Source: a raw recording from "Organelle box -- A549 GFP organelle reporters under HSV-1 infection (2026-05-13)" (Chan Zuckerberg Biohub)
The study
Live A549 human lung adenocarcinoma cells, each well carrying one of eight GFP-tagged organelle markers, are filmed uninfected or after adding mCherry-tagged herpes simplex virus 1 (HSV-1) at MOI 3.

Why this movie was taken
It is one of 15 infected fields (well B4) for the marker VPS35; 9 uninfected fields (well A4) are the control. The collection pairs organelle, label-free, virus and DNA images; this field was not chosen for what it shows. Top left: GFP-VPS35 (retromer / endosomes), maximum projection that may not span the cells' whole depth. Top right: label-free phase, one plane, reconstructed from brightfield. Bottom left: the virus's mCherry, which fills infected cells, one plane. Bottom right: Hoechst (DNA), one plane. Spinning-disk confocal, 0.352 µm per pixel as stated; 8 frames at 0, 3, 6, 9, 12, 15, 18 and 21 h after virus was added. Cells can move, divide or detach unseen between frames. Fluorescence is reduced in size and shown at gamma 0.7 with fixed contrast; the brightest parts can saturate. Bleaching, drift and focus are not corrected. Fields of one well may overlap and are not independent replicates.

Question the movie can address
Do the VPS35 signal, cell shape, viral mCherry and DNA stain change over 21 h after virus is added, and if so when and in which cells?

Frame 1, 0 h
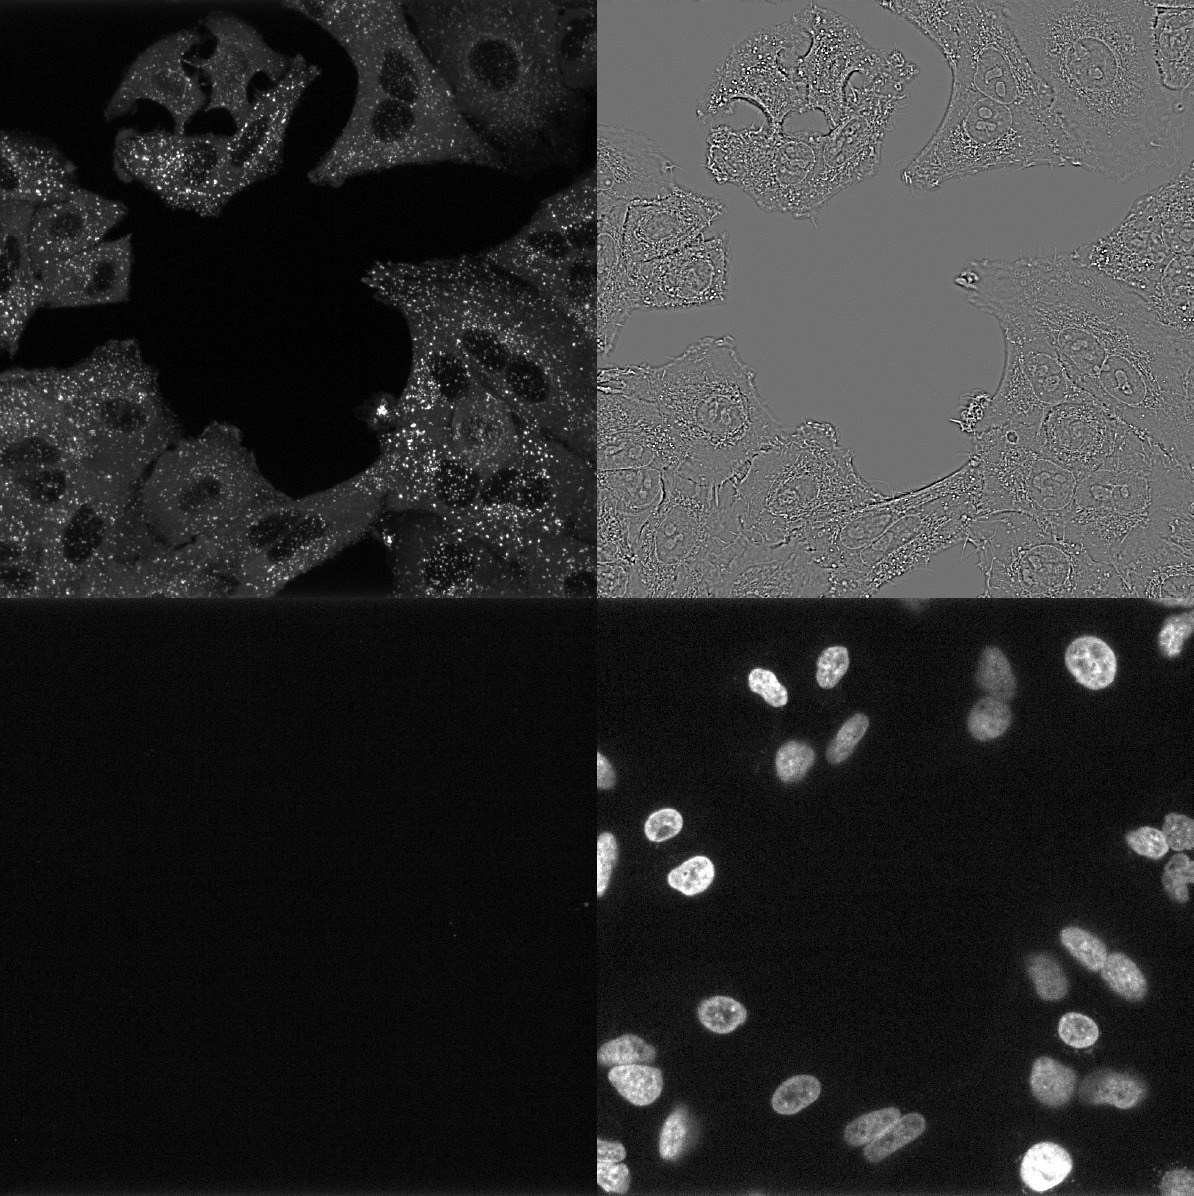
These A549 lung epithelial cells are at the starting point of infection, with endosomal sorting apparently in working order and no viral protein detectable. VPS35 is the core of retromer, a cytosolic complex that docks on endosomes and rescues membrane proteins from lysosomal degradation, returning them to the trans-Golgi or cell surface. GFP-VPS35 shows both pools: discrete puncta, probably endosomes, scattered through the cytoplasm, and a diffuse cytosolic haze that is largely excluded from nuclei. Neighbours differ in haze and in punctum number, so each cell needs to be compared with its own baseline.

The cells are flat and attached, forming patches around open substrate, and their oval nuclei have textured chromatin and distinct nucleoli. The mCherry channel is essentially empty, as expected before viral genes have been expressed; it cannot show whether virions have already bound or entered.

In other work, HSV-1 delivers its DNA to the nucleus, builds replication compartments that displace host chromatin, and acquires its final envelope from trans-Golgi or endosomal membranes. The experiment therefore asks whether retromer-bearing endosomes reorganize as infection proceeds. At a nominal MOI of 3, about 95% of cells would receive at least one infectious particle, though probably not synchronously.

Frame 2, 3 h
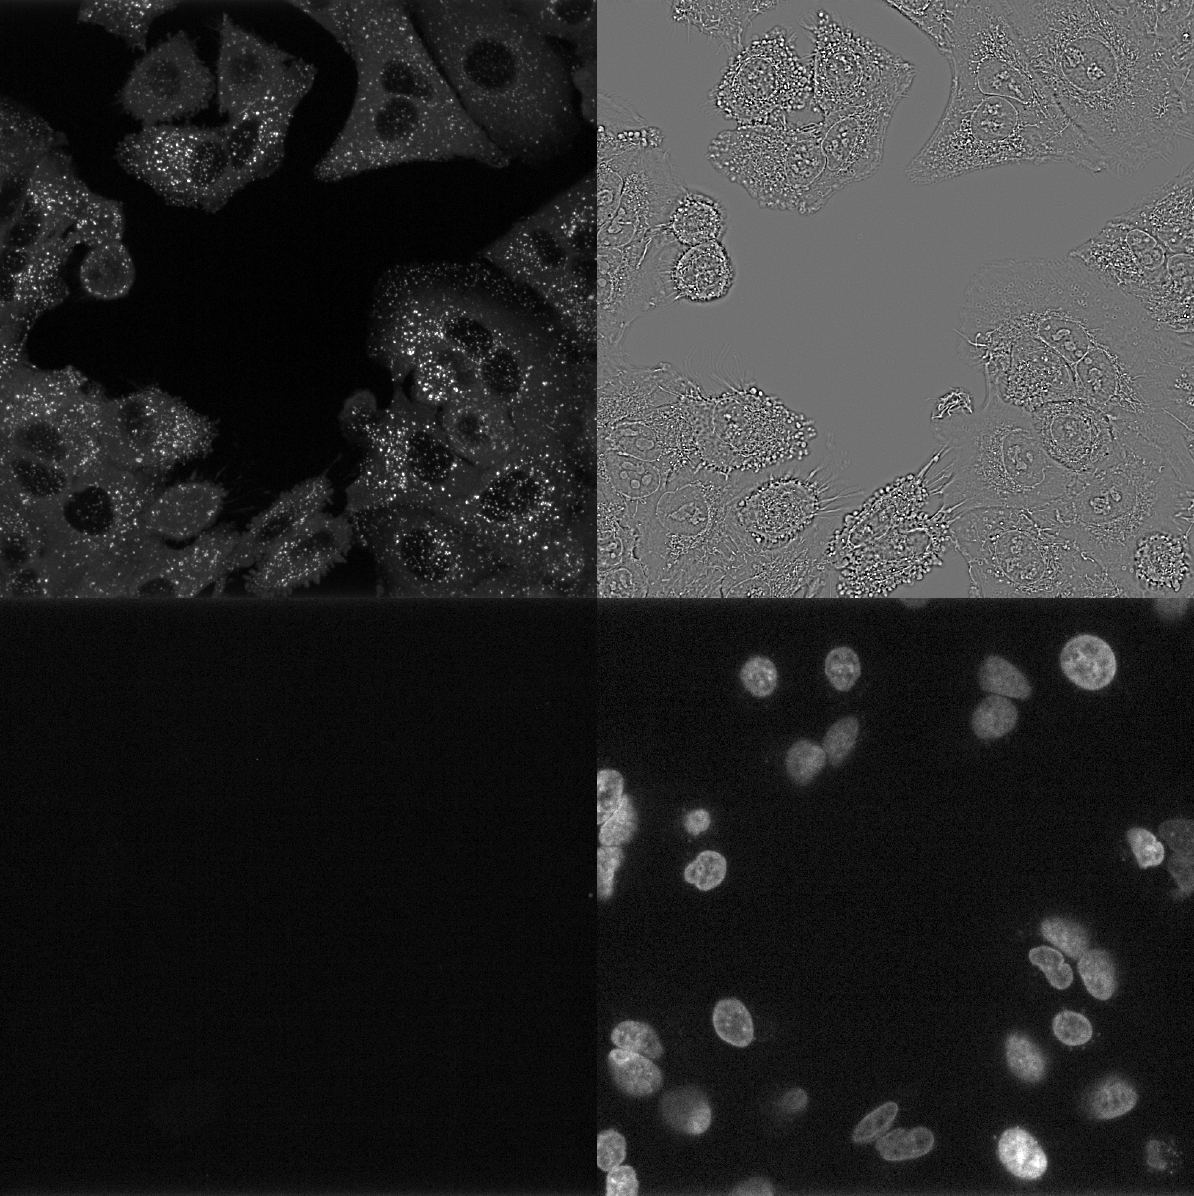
Some cells are giving up their spread shape before any strong mCherry expression, while most neighbours stay flat. Two cells at the edge of the left patch have rounded up, and several along the lower patch have contracted into thick, knobbly bodies, some trailing thin processes, probably retraction fibres still anchored to the substrate. Actomyosin contraction and loosened adhesions would produce this. Early infection is a plausible trigger, since HSV-1 rounds cells in other work, and one contracted cell, the oval cell of the lower-left patch, already carries barely detectable mCherry. Handling stress or normal motility could do the same, and knobbly cells also occur in uninfected fields. No mitotic chromosomes are seen in these nuclei, which argues against division.

VPS35 remains punctate at its starting density, so retromer is still on membranes. In one cell of the right-hand group, puncta have gathered beside a newly indented nucleus as the cell compacted against a binucleate neighbour; crowding could explain this without altered sorting. Hoechst has dimmed in flat and rounded cells alike, and somewhat in uninfected fields too, so bleaching, dye loss or focus is likelier than a viral effect on chromatin. No replication compartments are evident.

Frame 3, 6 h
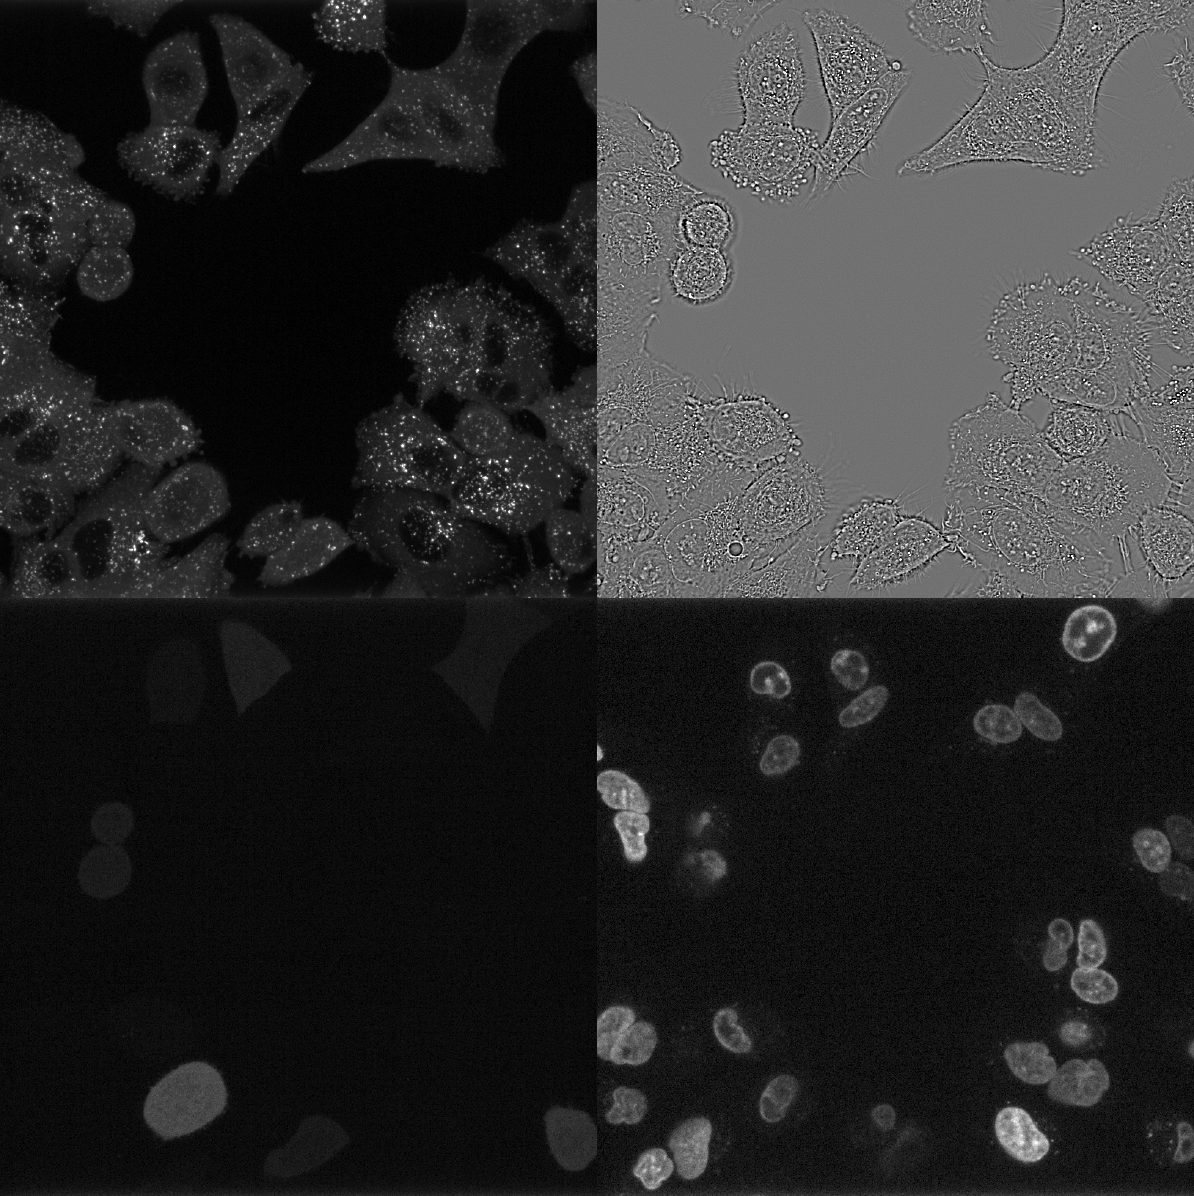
Viral gene expression is now clear in several cells, and some of their nuclei are already being remodelled. Nine or ten cells contain mCherry, from barely detectable to strong in the oval cell of the lower-left patch. That cell was faintly positive at 3 h, while the others became detectable between 3 and 6 h, so onset is unsynchronized. In the three expressing cells along the top edge, Hoechst has moved to the nuclear rim and a few interior clumps, leaving dim spaces. Expanding replication compartments probably displace the host DNA, though nothing here labels them. Most mCherry-negative neighbours keep even chromatin, but nuclei of the compacting right-hand group already have brighter edges, so remodelling can precede detectable reporter.

Both cells that had rounded at the left patch are now mCherry-positive, supporting infection as the trigger. Contraction is not unique to expressing cells, however, and the oval cell has smoothed and respread since 3 h.

Several expressing cells show mostly diffuse VPS35. The oval cell was hazy from the start, but the large top-edge cell began with many fine puncta and has lost about a third of their density. Retromer may be leaving its endosomes, or fewer endosomes may be resolved. Punctate neighbours show that retromer remains on membranes elsewhere.

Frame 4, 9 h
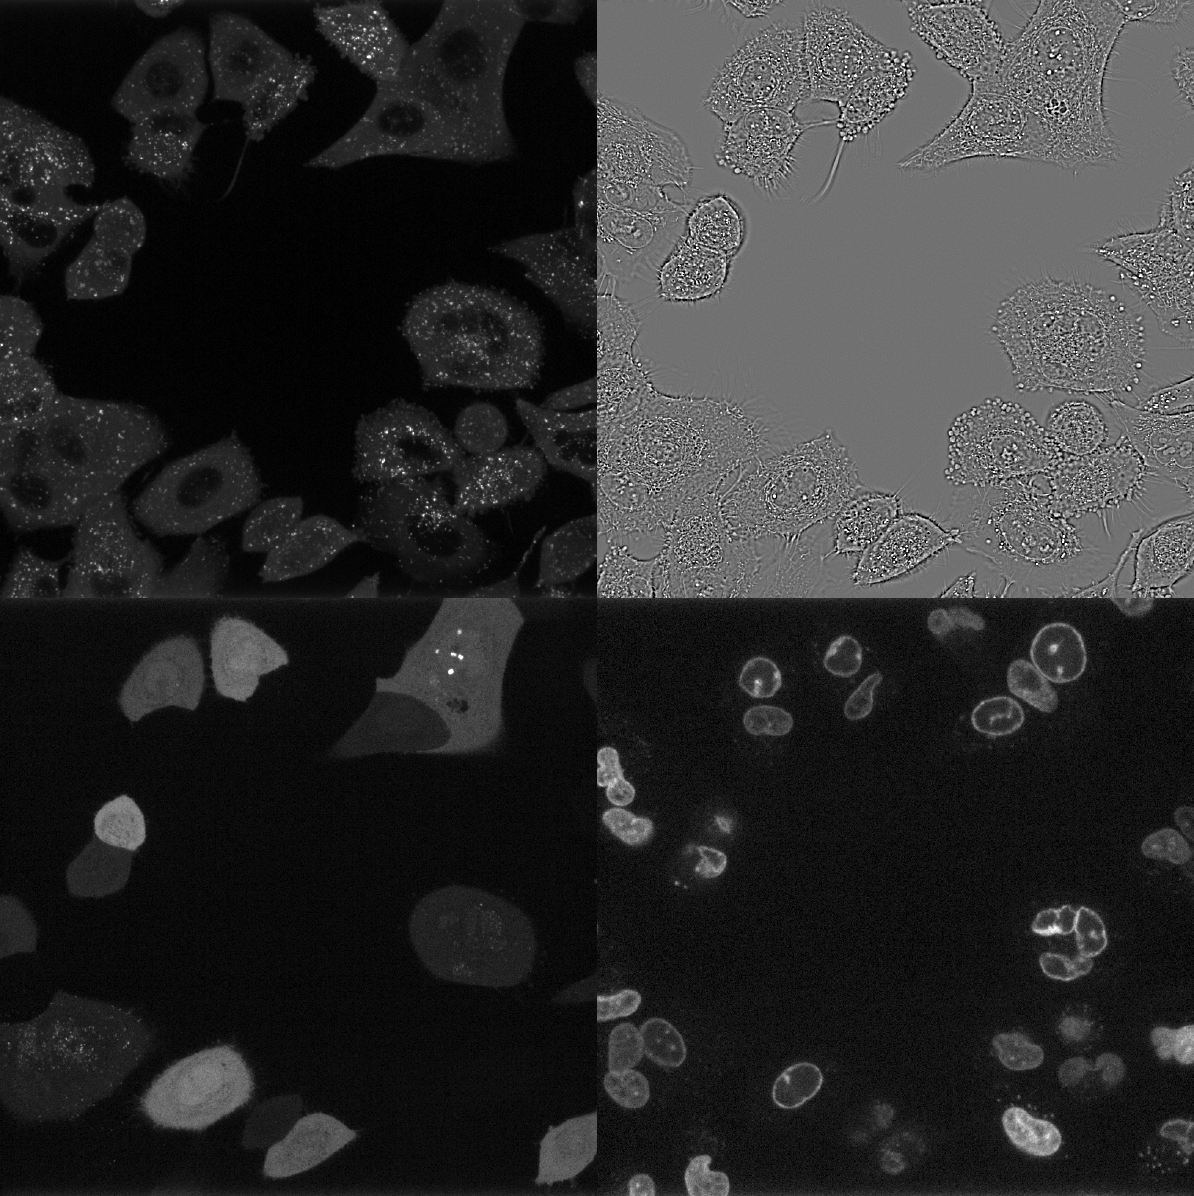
Infected neighbours now appear to be merging, as viral expression spreads to about fifteen cells. In the right-hand group, a compact mononuclear cell and a binucleate neighbour had a clear border at 3 h; one smooth body with three rimmed nuclei now shares a single dim mCherry level. In the lower-left patch, the knobbly cell was faintly positive alone at 6 h, and one mCherry level now covers its nucleus and two more. The large top-edge cell likewise fills territory that a negative neighbour held at 6 h, including a still-even nucleus. Fusion by viral glycoproteins best explains all three, though overlap is not excluded; in other work fusion is rare in HSV-1 infection, and certain viral mutants make syncytia (PMC5962101).

Chromatin rims have spread: the oval cell gains one only now, despite strong expression at 6 h, while the three-nucleus cell has rims at dim mCherry, so reporter level is not a simple clock for nuclear replication. The oval nucleus holds about 1.2 times the cytoplasmic mCherry. Foci over the large top-edge nucleus and fine points in the lower-left cell may be viral protein assemblies.

VPS35 puncta persist in the three-nucleus cell but have thinned in strong expressers. Rounded left-patch cells have partly flattened while mCherry-negative cells at lower right contract.

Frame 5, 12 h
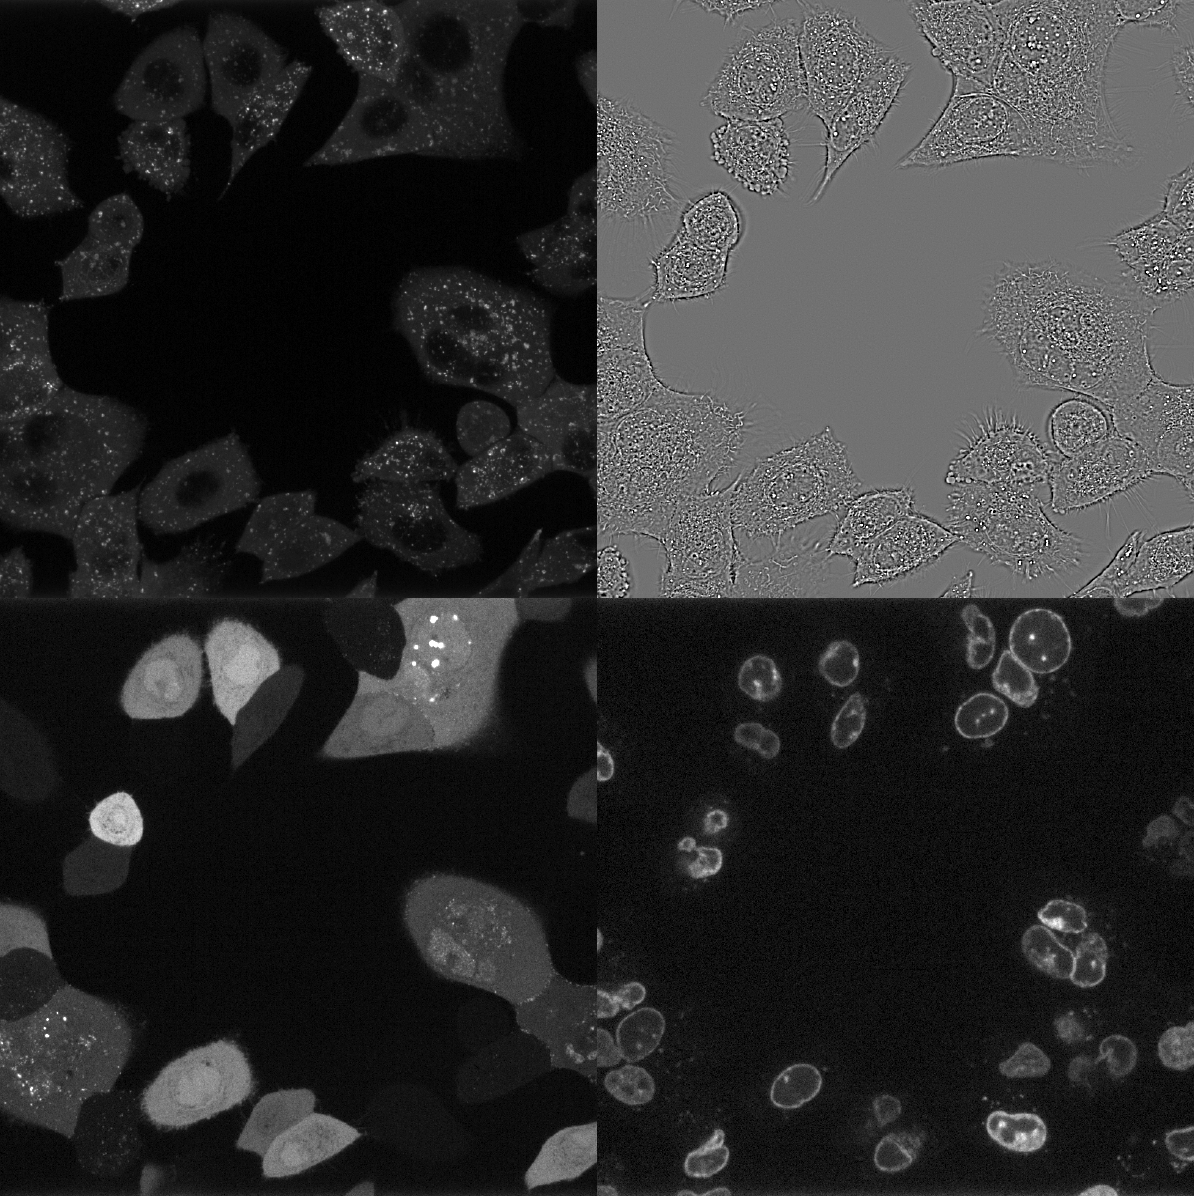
Viral expression has reached most cells and is accumulating in more nuclei. About twenty cells carry mCherry, including most nuclei in view. In the top-left pair the nuclear excess over cytoplasm has grown since 9 h, to about 1.3-fold in the brighter partner; the oval cell holds its earlier excess, and the lower top-edge cell now shows one. Either tagged viral protein is being imported or it is retained there. The multinucleate cell has granular nuclear mCherry and puncta along its margin and contact with its neighbour; these might be assemblies or particles moving to the surface, though the tag's identity is unknown. In the large lower-left cell the earlier fine points have become fewer, brighter foci, most of them over nuclei.

Chromatin rims have reached weak expressers, including the slender top-left cell and the punctate top-edge cell. The once-even nucleus inside the large top-edge cell is now remodelled too, as expected if it shares that cell's infected cytoplasm. Sharp mCherry steps elsewhere show that most contacts have not fused.

Knobbly cells have smoothed and respread despite infection. VPS35 puncta persist in weak expressers and the multinucleate cell, but their density across the field is down by about a third, while uninfected fields stay nearly constant. Flattening alone does not readily explain that; retromer release or loss of resolvable endosomes could.

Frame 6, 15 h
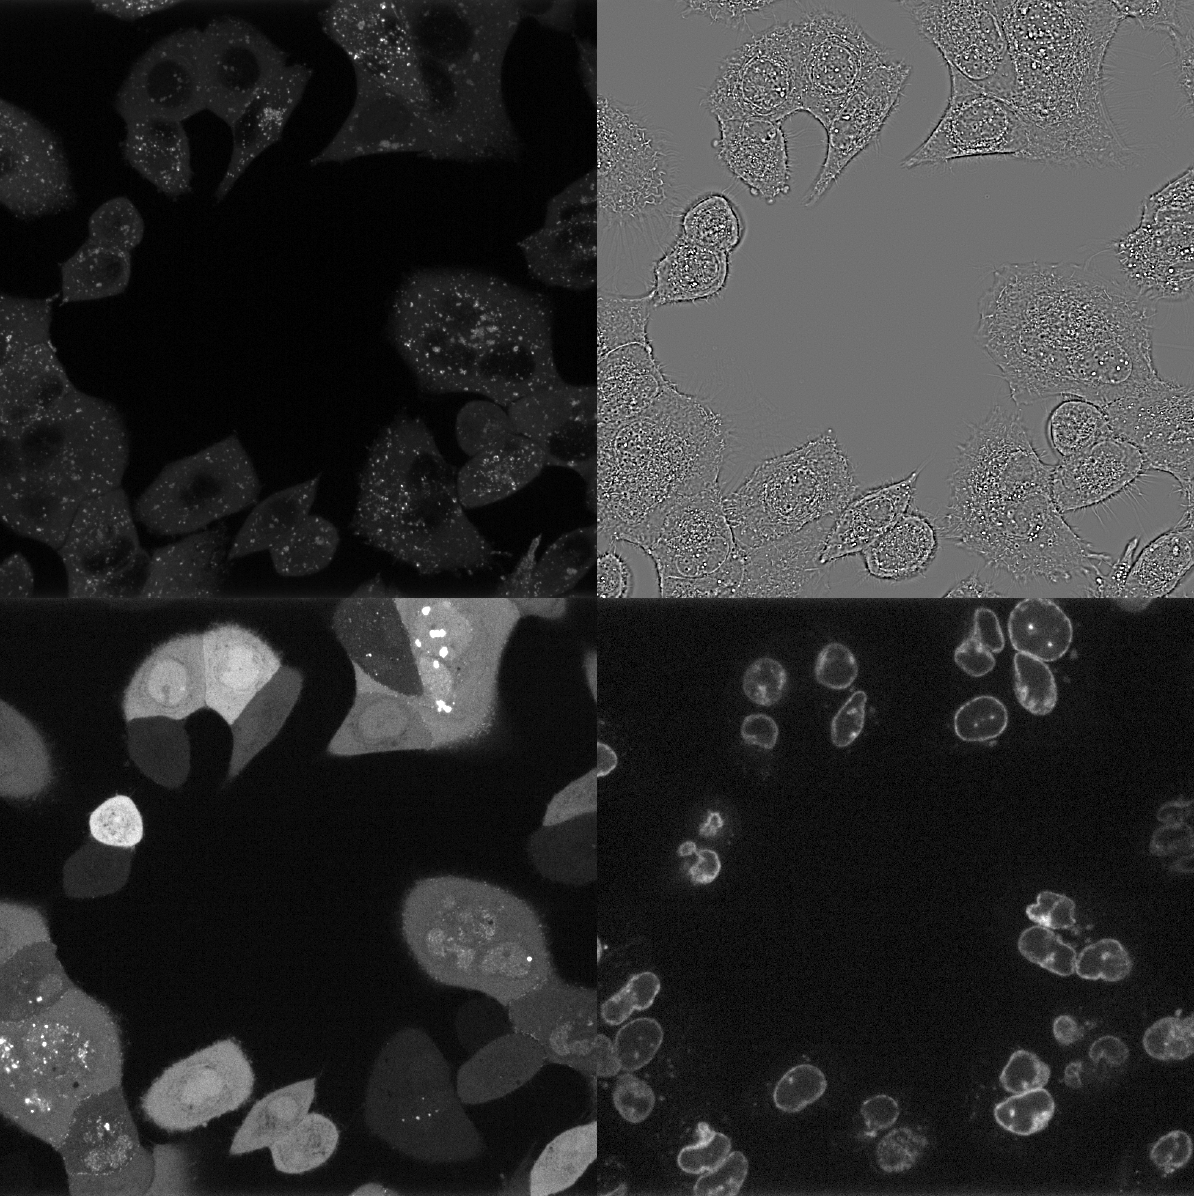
Late infection is now reorganizing cytoplasm as well as nuclei. Every nucleus in view lies in a cell with some mCherry, now including the punctate cell beneath the top-left pair. In the large lower-left and top-edge cells the intense foci have grown and multiplied. About three quarters of the focal area in the first, and nearly all in the second, overlies Hoechst-stained nuclei, which fits nuclear or perinuclear viral protein assemblies. A smaller cluster beside a lower-left nucleus could be a cytoplasmic assembly or envelopment site.

The slender top-left cell has gathered its scattered VPS35 puncta into a cluster beside the nucleus, and the multinucleate cell's puncta look larger and more central. Endosomes are probably being drawn in along microtubules. Retromer remains on membranes in these cells, so redistribution dominates here even as puncta thin out elsewhere.

Two neighbours at lower right, bordered at 12 h, now form one flat body with two touching, rimmed nuclei, even mCherry and a row of foci inside the lower nucleus. This suggests another local fusion, though overlap is possible. The top-left pair, now pressed together, keeps a sharp mCherry step, so contact alone does not fuse cells.

